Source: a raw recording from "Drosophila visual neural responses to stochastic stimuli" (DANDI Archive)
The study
The authors manipulate ion channel expression in single cell types of the fly motion-detection circuit and ask how the timing of excitatory and inhibitory inputs sets the speed tuning of the direction-selective T4 (light edge) and T5 (dark edge) neurons.

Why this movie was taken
It is one of many recordings, and by its label a genetic control: a female Drosophila with the CT1 driver but no manipulation, for comparison with altered flies. Two-photon imaging (930 nm) of T4/T5 in the optic lobe of a living fly; GCaMP6f brightens as calcium rises. Left: fluorescence, fixed contrast. Right: dF/F against each pixel's 25th percentile, -100% (black) to +528.7% (white), so no change is dark grey. Only the first 59.69 s of a longer session (780 of 12762 raw frames), 4 raw frames averaged, about 0.31 s per frame if the stated 13 Hz is right (the series header says 3 Hz). The session included random gratings, but stimulus identity and times in this clip are not stored. Scale unknown; orientation may be altered. Stored frames appear motion-corrected; 36 were moved back, so black margins and jumps can occur. Horizontal stripes or uniform flicker are probably stray stimulus light. No structures are labelled.

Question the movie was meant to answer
Does T4/T5 calcium fluorescence change during visual stimulation in this control fly, and if so where and when?

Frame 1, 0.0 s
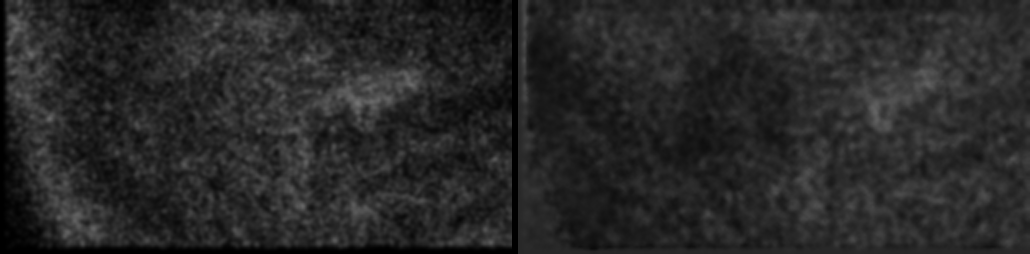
T4 and T5 neurons turn changes in light into direction signals. T4 dendrites in the medulla's innermost layer read moving light edges, and T5 dendrites in the outer lobula read dark ones. Both send axons to the lobula plate, where four layers each collect one preferred direction. From other work, each dendrite compares excitatory and inhibitory inputs that arrive from neighbouring points with different delays. CT1, a wide-field GABAergic cell, supplies local inhibition to these dendrites. This fly carries the CT1 driver with no manipulation, so its inhibition should be intact and its responses should give the normal reference. When motion depolarises a T4 or T5 cell, calcium enters and GCaMP6f brightens. That report is slower than voltage, so millisecond input timing is not seen directly.

At the start, the neuropil looks mostly quiet, with weak, grainy fluorescence. A curved band at the tissue's edge is visible in raw fluorescence but not raised in dF/F, so it probably reflects resting indicator rather than activity. One elongated patch of neuropil is modestly bright in both, suggesting calcium slightly above its own baseline, perhaps in a cluster of terminals or dendrites. A single frame cannot show whether a stimulus is driving it, nor which neuropil it belongs to.

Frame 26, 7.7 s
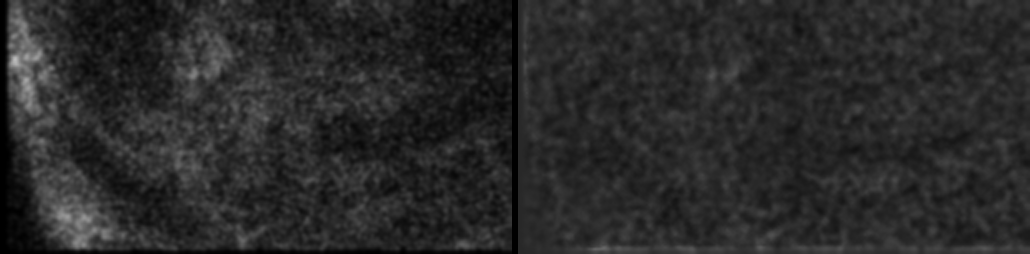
The T4/T5 neuropil is now close to its resting calcium level, with no clear visual response after the first second or two. The elongated patch lost most of its dF/F signal by about 1.5 s and was near baseline by 2.5 s. A compact inner focus also flared, to about +130% at 0.6 s, and was fading by 1.2 s, so brief local calcium entry near the start is plausible. GCaMP6f could fall that fast once calcium entry stops and pumps clear the cytosol. The curved band jumps up within the first 0.3 s, too abruptly to interpret, so a small settling of the brain or the recording may contribute, and my reading of the patch as raised calcium remains uncertain.

From about 2.5 s the band stays bright in fluorescence yet within a few percent of its dF/F baseline, as expected of resting indicator. A small spot in the inner neuropil is faintly raised at 6.5 and 7.7 s, barely above noise; it could be weak local calcium entry. This quiet gives a resting reference, but cannot show whether a stimulus was absent or simply ineffective here.

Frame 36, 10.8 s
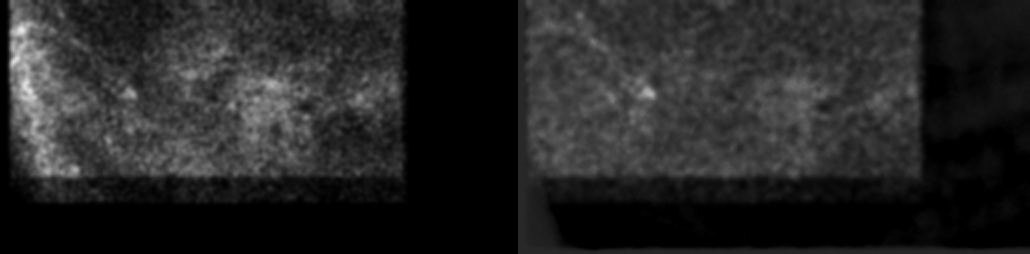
Neurites and patches of the T4/T5 neuropil leave their quiet state and brighten in turn, probably as calcium enters. A streak at the lower border and a site at the far edge from the curved band rise by 8.6 s, and the far-edge site exceeds +100% by 8.9 to 9.2 s. A thin process, probably an axon or neurite running from the band inward to a bright swelling, appears at 9.2 s and is fully lit by 9.8 s. Foci between the far edge and the inner neuropil follow at 9.8 to 10.2 s, then a broader patch nearer the band by 10.2 to 10.8 s, as the first foci fade. Neighbouring sites activating in sequence would suit a pattern moving across this retinotopic map, though no stimulus timing confirms that.

The band itself rises from near baseline at 8.6 s to about +35% at 9.8 s, before any corrected margin appears, so calcium probably rises there too. The brain also moves, with margins from 10.2 s, so the later, tissue-wide brightening may partly reflect a focal shift. The process and first foci precede those margins and hold position through them, which favours activity.

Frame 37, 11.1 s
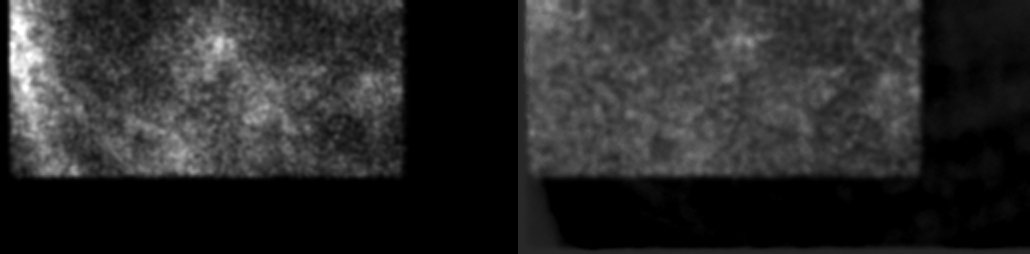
The T4/T5 neuropil shows a different set of bright sites within about 0.3 s, probably because calcium changes while the brain is also displaced. The thin process can no longer be followed, but its swelling only falls by about half, from about +200% to +95% dF/F. GCaMP6f could fall that far once calcium entry stops, although a shift out of the focal plane could add to it. The broad patch in the inner neuropil fades, while a compact focus beside it rises in both measures, from about +20% to +110%.

The upper part of the curved band rises strongly, from about +57% to +110%, and as much in its interior as along its outer edge. Misalignment alone would raise mainly the edge, so broad calcium entry is likely, perhaps in many cells at once.

The corrected margin also deepens: the 10.8 s image blends shifted and less-shifted raw frames, whereas this one appears shifted throughout. The far edge is outside the valid image, so whether activity persists there cannot be judged. The order of the earlier sites still fits a moving pattern, because they lit up before this displacement.

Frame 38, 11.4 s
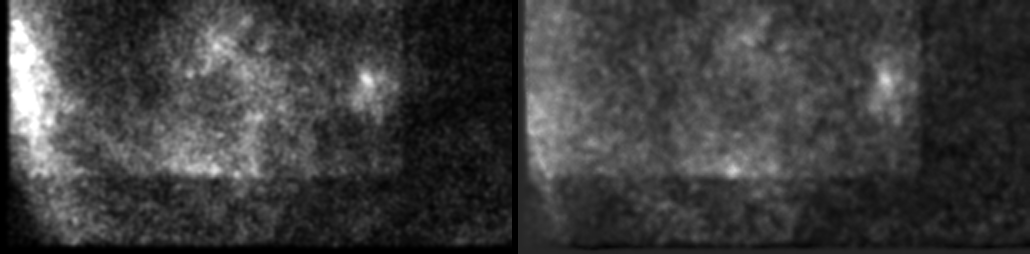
The T4/T5 neuropil now has a strong local signal between the inner neuropil and the far edge, a good candidate for calcium entering a small cluster of terminals or dendrites. It reaches about +190% dF/F, from +80% at 11.1 s, and occupies the same place as the foci of 9.8 to 10.2 s, so the same cells are probably active again. The far-edge site of 8.6 to 9.2 s lies farther out, in the dimly filled margin, and cannot be judged.

The curved band brightens further, with its upper stretch at about +175%, in the interior as well as at the edge. Calcium rising in many cells fits this better than displacement alone. The brain is still moving, however: the formerly empty margins are now dimly filled, so this image mixes strongly and less shifted raw frames. Another focus, in the inner neuropil on the side toward the lower border, is cut off at the old margin, so its extent is unreliable. The compact focus from 11.1 s stays near +125%, and is less distinct only because its surroundings have risen.

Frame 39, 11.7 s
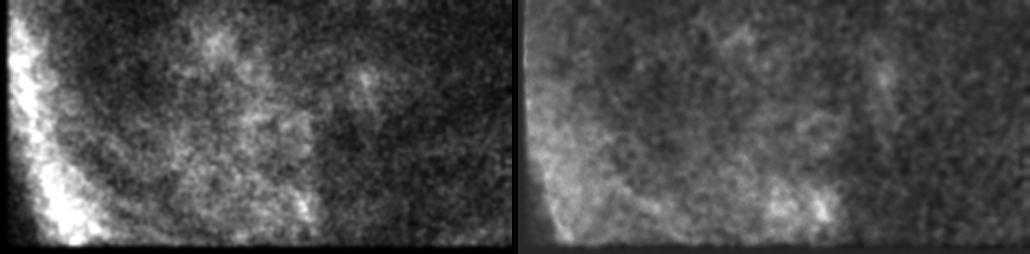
The T4/T5 neuropil shows its strongest signal at a new place, and calcium activity is probably beginning to move away from the curved band. Two neighbouring foci in the inner neuropil stand out in both measures, the brighter at about +410% dF/F. They lie farther from the band than the focus that was cut off at the old margin at 11.4 s. Terminals or dendrites recruited one after another could produce this. The brighter focus abuts a straight edge, but that edge stays in the same place from the start of the recording and is not a new correction margin, so the focus is not created by it.

The focus of 11.4 s, between the inner neuropil and the far edge, dims from about +190% to +135% and keeps its position, consistent with calcium beginning to clear.

With the lower margin filled again, the band's lower stretch stands at about +210% and its upper stretch has eased to about +130%. A rise this large across the band's width is more than residual misalignment would give, so calcium is probably raised there as well.

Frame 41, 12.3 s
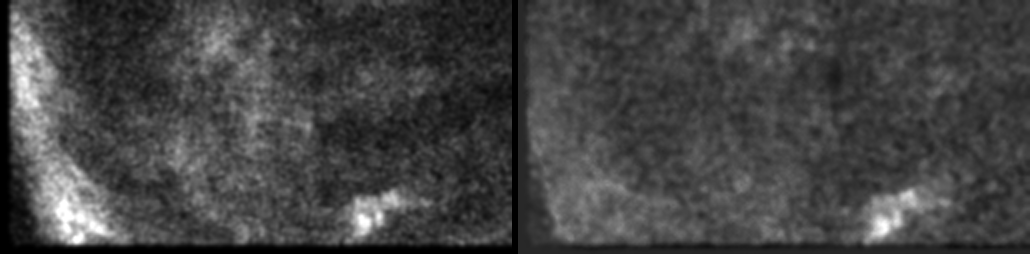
A cluster of T4/T5 neurites near the lower border of the field is probably taking up calcium as activity moves outward from the inner neuropil. A compact, lobed focus appears by 12.0 s, farther from the curved band than the 11.7 s foci, whose remnants are still faint beside it. By 12.3 s those remnants are gone, while the cluster, now near +490% dF/F, extends a branch-like arm still farther from the band. The arm probably marks neighbouring terminals or dendrites joining in, since each new site lies beyond the last and the tissue itself holds its place.

The band falls over the same 0.6 s, from about +130% to +80% in its upper stretch, and its outline does not change. A decline of that pace suits calcium clearing from many cells after a shared rise.

The site that flared at 11.4 s, between the inner neuropil and the far edge, fades to about +60%, also consistent with calcium clearance. A moving stimulus could recruit sites in turn, but its timing is unknown.

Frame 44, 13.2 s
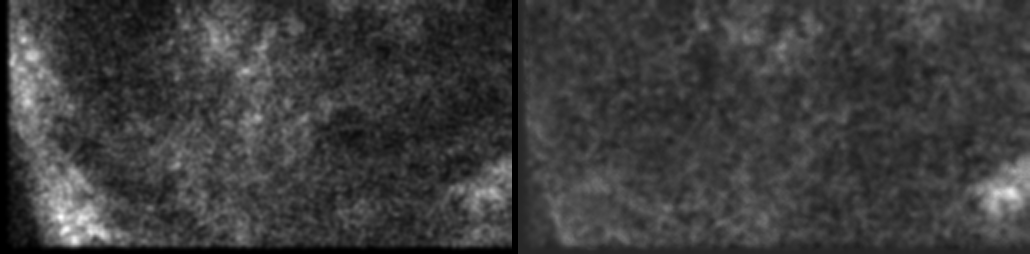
Calcium activity is travelling through the T4/T5 neuropil, as expected if a moving pattern excites neighbouring retinotopic columns in turn. From 12.3 to 13.2 s the active cluster advances away from the curved band in both fluorescence and dF/F, keeping to one narrow strip of neuropil that leads to the far edge. By 12.6 s its original position has dimmed sharply and the arm's region has become the bright part. The far end of the strip is clearly bright by 12.9 s, and by 13.2 s activity is concentrated there. Since 11.4 s the front has moved outward at a roughly steady pace, holding a local peak near +400 to +490%.

The band and inner neuropil hold their positions, so sideways brain movement cannot explain this travel, and a tilted focal shift would not be expected to keep to one strip. Along the path each site's signal falls within roughly 0.3 to 0.6 s, so calcium entry there is probably brief. In three other control recordings of this dataset, activity crosses the same way near 12 s, which makes visual drive likely, although the stimulus itself is not recorded.

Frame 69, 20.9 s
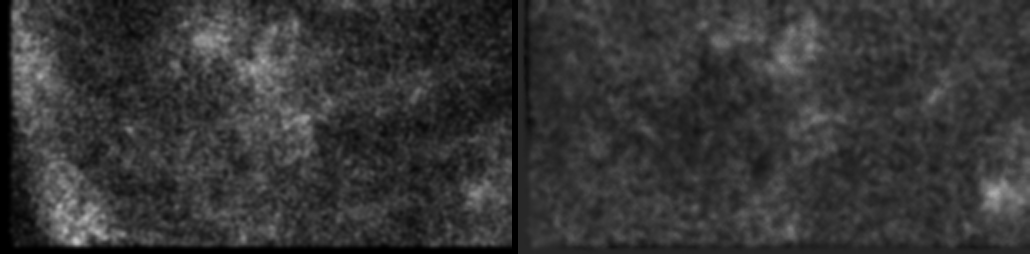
The T4/T5 neuropil has stopped showing the travelling wave and now holds raised calcium at a few fixed sites. The far-edge cluster, where the wave ended, falls from about +250% to +145% within 0.3 s, then fluctuates between roughly +110 and +195% through 20.9 s without returning to baseline. Its core keeps its place, so the same terminals or dendrites are probably driven for about 8 s, for example by contrast that has stopped moving in their part of the visual field. That cause is a guess.

From about 16 s, patches of inner neuropil rise as well, and one is clearest at 20.9 s. The inner neuropil as a whole stays about 40 to 55% above its earlier quiet level. A short, slender neurite between the inner neuropil and the far edge appears at 15.7 s and is sharper at 19.7 s. A separate focus at 15.7 s has almost gone by 17.2 s.

The band falls quickly at first, from about +40% at 13.2 s to +15% by 15 s in its upper stretch, then stays near that level, as expected if calcium clears there. Focal drift may add to the slow changes, but it would not readily hold one cluster bright while the band declines.

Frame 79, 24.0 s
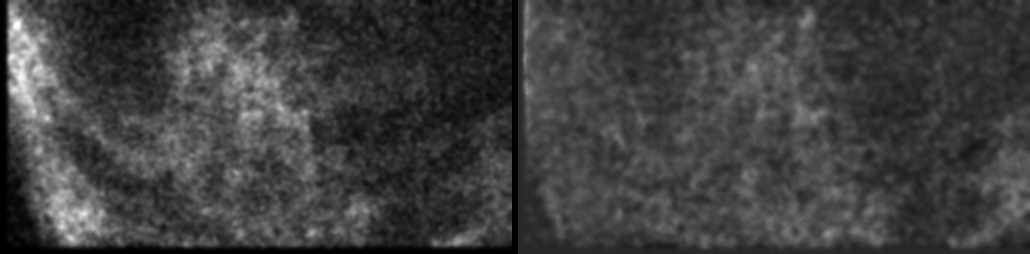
The T4/T5 neuropil leaves its fixed pattern as a new wave of calcium activity probably starts outward from the curved band. The far-edge cluster and inner patches stay raised through 22.5 s, which suggests sustained calcium. At 23.1 s a focus lights on the inner neuropil's band-facing side, at 23.4 s another appears deeper within it, and by 23.7 to 24.0 s raised dF/F has spread toward the lower border, beyond those foci. This order matches the outward direction of the 11.4 to 13.2 s wave. The far-edge cluster meanwhile gives way to a diffuse patch and a thin streak, about a third weaker.

The band and the broad inner neuropil rise together, from about +10% and +40% at 22.8 s to +80% and +90% at 24.0 s. The band keeps its outline and only small edge shifts are seen, so its sharper contrast with the dark gap probably reflects more calcium rather than better focus. If the band holds cell bodies, this would be their share of a response spread over many cells. A change of depth cannot be fully excluded, and stimulus timing is unknown.

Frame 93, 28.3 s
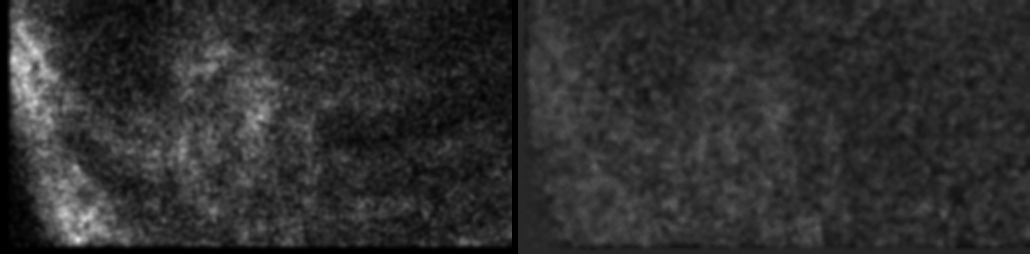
A wave of calcium activity reaches the far part of the T4/T5 neuropil, then the whole tissue settles toward rest. At 24.3 s a compact focus near the lower border flares to about +400% dF/F, at the place the 12.0 to 12.3 s cluster occupied. By 24.6 s it has given way to roughly parallel, elongated streaks reaching toward the far edge, and by 24.9 s to a fainter outline at the far edge itself, almost gone by 25.5 s. The sites light in order away from the curved band, as neighbouring columns would under a moving pattern.

The band peaks with the wave's end, near +120% at 24.9 s, and falls to about half within 2 s and to +40% by 28.3 s. The inner neuropil falls alongside it. This smooth decline, with the band's pattern unchanged, fits calcium clearing from many cells better than a focal shift. A thin rim of raised dF/F on the band's outer edge shows only a slight displacement. The far-edge cluster that had stayed bright since 13.2 s is now near baseline.

Small dark gaps within the band may be nuclei, which largely exclude GCaMP6f; if so, the band could contain cell bodies, though the grain leaves this a guess.

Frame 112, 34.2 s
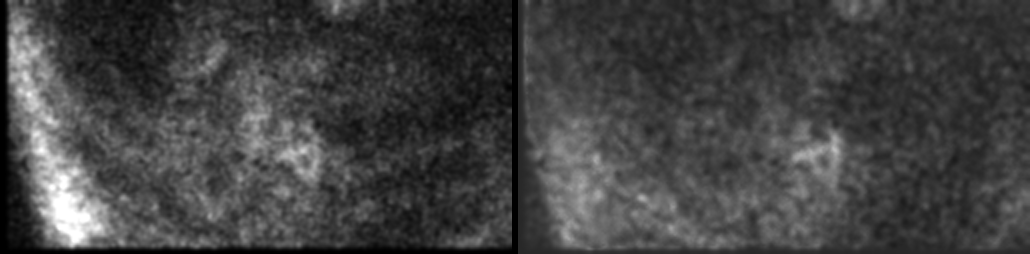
A strong wave of calcium activity sweeps through the T4/T5 neuropil from the far edge toward the curved band. dF/F first settles to baseline by 31.4 s while the inner patches stay visible, so much of their brightness is resting indicator. A faint spot at the far edge at 32.3 s reaches about +400% by 32.6 s. The bright zone then advances inward without a pause, as a beaded row near +500% at 33.2 s, as a longer row nearer the band at 33.5 s, and as an arched inner focus near +300% at 34.2 s. It keeps to a second strip of neuropil, roughly parallel to the one the outward waves followed, which is only weakly raised.

The band and inner patches hold position, so displacement cannot explain the travel. Activity in one strip for one direction would suit lobula plate layers, where neighbouring layers prefer opposite directions [PMC5582866], although the neuropil is not identified here. In three other control recordings activity also crosses this way at 33 to 35 s, which makes visual drive likely.

Behind the front, one end of the band rises to about +200% by 34.2 s while the other is near +60%, so activity probably enters its cells unevenly. A spot at another border brightens at 33.5 to 33.8 s.

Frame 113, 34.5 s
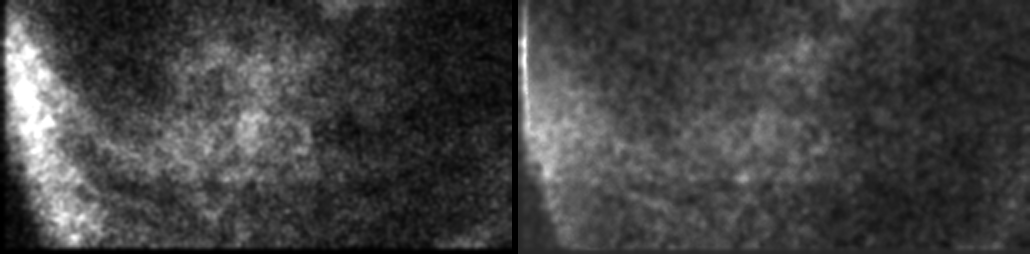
Calcium probably keeps rising in the T4/T5 cells of the curved band as the inward wave ends, while the brain starts to move. The band's far end from the first bright stretch now doubles, from about +60% to +120 to +130% dF/F, in its interior as well as at its edge. The stretch that led at 34.2 s appears dimmer, but it lies where the image is mixed with empty margin, so that fall is not reliable. This order, one end and then the other, fits activity passing along the band.

The displacement is real but smaller in effect: the band's outer edge moves slightly outward, and a thin rim of very high dF/F appears there, as expected when indicator moves onto pixels with a dark baseline.

The arched inner focus, the front of the wave at 34.2 s, loses its shape within 0.3 s and leaves diffuse patches nearer the band, near +90% on average. Brief calcium entry ending there, with activity moving on, explains this as well as displacement does. A neighbouring inner patch is bright in fluorescence but only modestly raised in dF/F, so much of it may be resting indicator.

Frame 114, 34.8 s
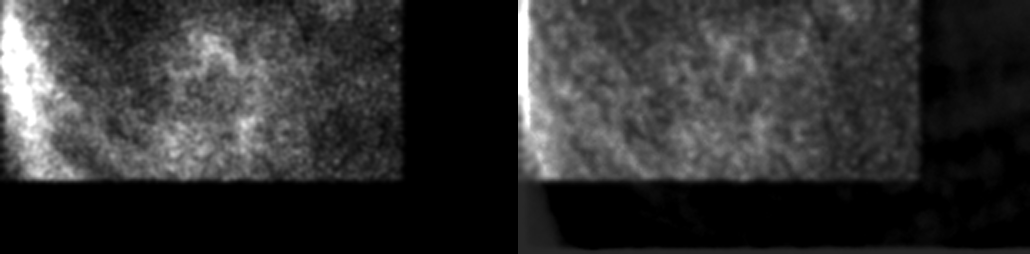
The T4/T5 tissue is displaced about as far as at 11.1 s, while the curved band's signal stays at its height. The correction has left wide empty margins below and at the far side, where black dF/F means missing data, not calcium falling below rest. In the part of the band still in view, dF/F is near +150%, even away from the outer edge, so raised calcium in many of its cells probably persists. The outer rim of very high dF/F widens, as expected when indicator lands on a dark baseline, and the band's boundaries have shifted outward, so the tissue is still misaligned after correction.

An arch stands out in the inner neuropil, nearer the band than the wave front of 34.2 s, and dF/F there is about +120% against +35% at 34.5 s. Calcium entering a further set of terminals or dendrites could produce this, continuing the inward advance. Movement of a resting structure through focus remains possible, because the shift happened in the same 0.3 s.

The far edge and most of the strip the wave followed now lie outside the valid image, so their activity cannot be judged.

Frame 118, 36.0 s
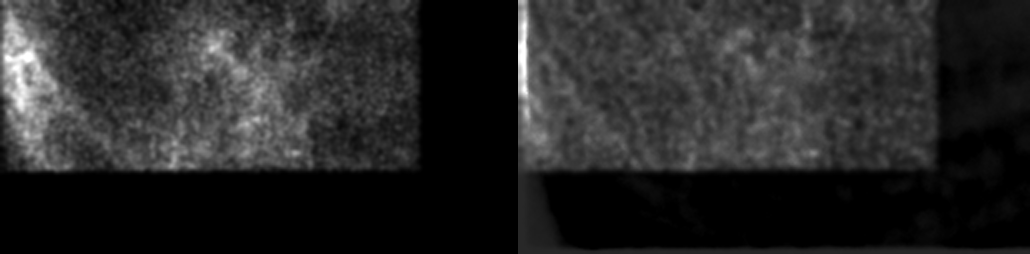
The T4/T5 tissue gives no new wave, and the signal left by the last one fades. dF/F sinks in the part of the curved band still in view, from about +150% to +70% in its interior between 34.8 and 36.0 s, and more slowly in the inner neuropil, from about +100% to +75%. The margins hardly change over this time, so a smooth fall to about half in 1.2 s fits calcium clearing from many cells. A gradual change of focal plane may add to it, since the brain remains displaced.

The arch peaks at 35.1 s, near +150%, becomes more compact, then a slanting streak that persists in fluorescence while its dF/F falls. It is probably a set of neurites or terminals whose calcium is declining and whose resting indicator remains visible. A small spot on its far side peaks in both measures at 35.7 s and nearly vanishes by 36.0 s; brief local calcium entry is possible, but it barely exceeds the noise.

As the band dims, brighter strands separate around dark gaps. These may be cell bodies with indicator-poor nuclei, consistent with my earlier guess but not proof of it.

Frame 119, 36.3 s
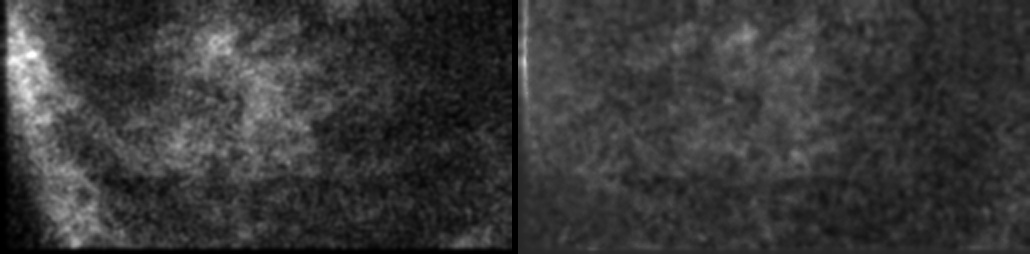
The T4/T5 tissue returns close to its usual position with its calcium still above rest. The empty margins fill within about 0.3 s. The upper curved band and the inner neuropil both stand near +80% dF/F, so they have not yet recovered from the rise at 34.2 to 34.8 s. The lower stretch of the band reappears with lower dF/F, but a faint step at the old lower margin shows that displaced raw frames are still averaged in, which dilutes it. The band's outer rim of high dF/F shrinks to a thin trace, which supports misalignment as the cause of that rim.

The far-edge region can be seen again and is only about 15 to 30% above baseline, with the same dilution possible. The wave that lit it at 32.6 to 32.9 s is therefore over there. One inner patch is compact and near +105%, so calcium may still be raised in a few of its terminals.

In the restored band, brighter outlines surround several dark gaps, modestly strengthening my guess that it holds cell bodies.

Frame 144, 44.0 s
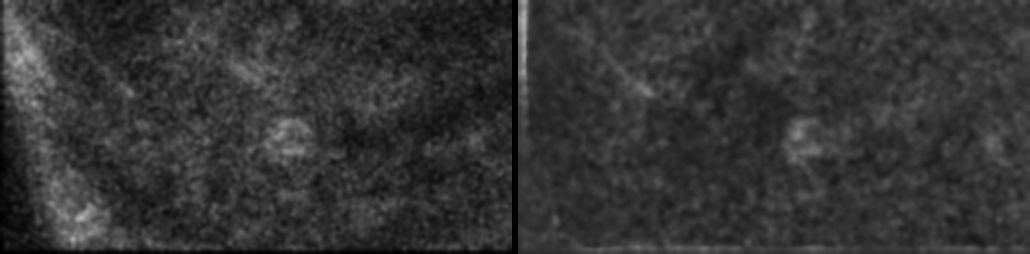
A few T4/T5 neurites probably hold raised calcium for several seconds while the curved band recovers. The band falls smoothly from about +80% to +15% dF/F, and the broad inner neuropil from about +80% to +30%, as expected if calcium clears after the shared rise. Against that decline, one compact inner focus stands out by 37.5 s and keeps its place, near or above +90%, through 44.0 s in both measures. A column of neurites joins it around 40.0 s and then fades, leaving a ring-like profile. Sustained drive of a few terminals would explain this, much like the far-edge cluster after 13.2 s, but here it follows a wave moving the other way.

The thin rim of high dF/F along the band's outer edge strengthens, so a small sideways displacement remains and slow drift may contribute. Far-edge sites are raised by about 60 to 90%, and another focus toward the lower border peaks near 42.5 s and fades.

Near the band, a spot persists from 40.0 s and a thin process leading to it is visible by 44.0 s. It resembles the process and swelling of 9.8 s, which suggests one fixed neurite active again.

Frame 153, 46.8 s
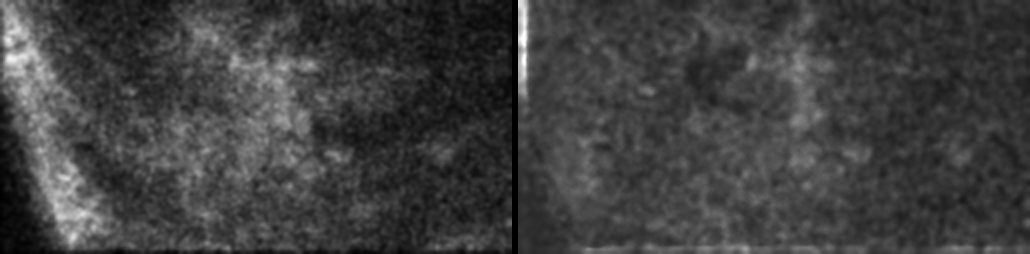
Calcium activity crosses the T4/T5 neuropil again, from the far edge toward the curved band, the same way as at 32.3 to 34.2 s and opposite to 11.4 to 13.2 s. By 44.9 s sites at the far edge rise in both fluorescence and dF/F. The active zone extends inward by 45.5 s, contracts to a compact streak by 45.8 s, peaks near +410% at 46.2 s as a lobed cluster, and is nearer the band by 46.5 s, while the far edge darkens behind it. The band keeps its place, so sideways movement cannot explain the advance. Both strips take part, with the one that carried the 33 s wave somewhat stronger, as expected if it prefers this direction. In three other control recordings activity also moves this way at 45 to 47 s, so successive columns excited by a moving pattern are the likely cause.

By 46.8 s the cluster is nearly gone, while the band rises from about 0% at 46.2 s to +60%, and the broad inner neuropil to about +80%. This follows the wave within a second, as the earlier band rises did, so calcium in many cells explains it at least as well as resting indicator returning to focus.

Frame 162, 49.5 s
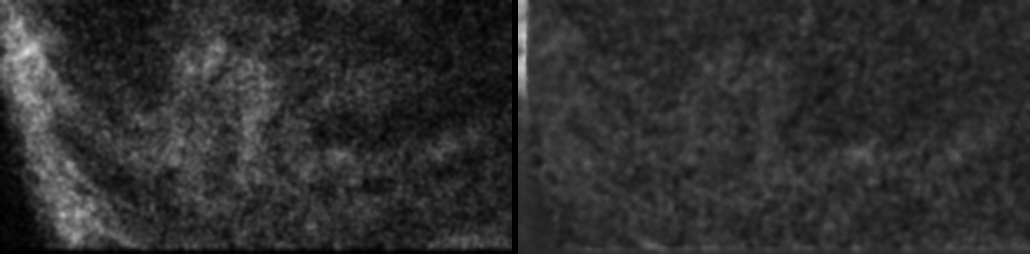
The T4/T5 neuropil settles back toward resting calcium after the wave, with no convincing new response. The curved band peaks near +80% dF/F at 47.1 to 47.4 s and falls to about half within 2 s, reaching +35% by 49.5 s; the inner neuropil falls from about +85% to +17%. This smooth decline resembles the one after 24.9 s, so it is probably calcium clearing from many cells. A strip of raised dF/F along the lower margin, which marks residual misalignment, also fades, so the tissue returning to its usual plane may add to the fall.

The broad inner brightness thins into two patches joined as an arch, clear in fluorescence but nearly flat in dF/F. These are probably neurites or terminals holding resting indicator, which agrees with my reading of the inner patches at 28 to 31 s.

A small hooked focus rises in both measures at 47.4 s and loses its dF/F signal by 47.7 s, so brief calcium entry is possible, as is a neurite crossing focus. A spot toward the far edge, present at 46.8 s, is faintly raised again at 49.5 s, too weakly to count as a response.

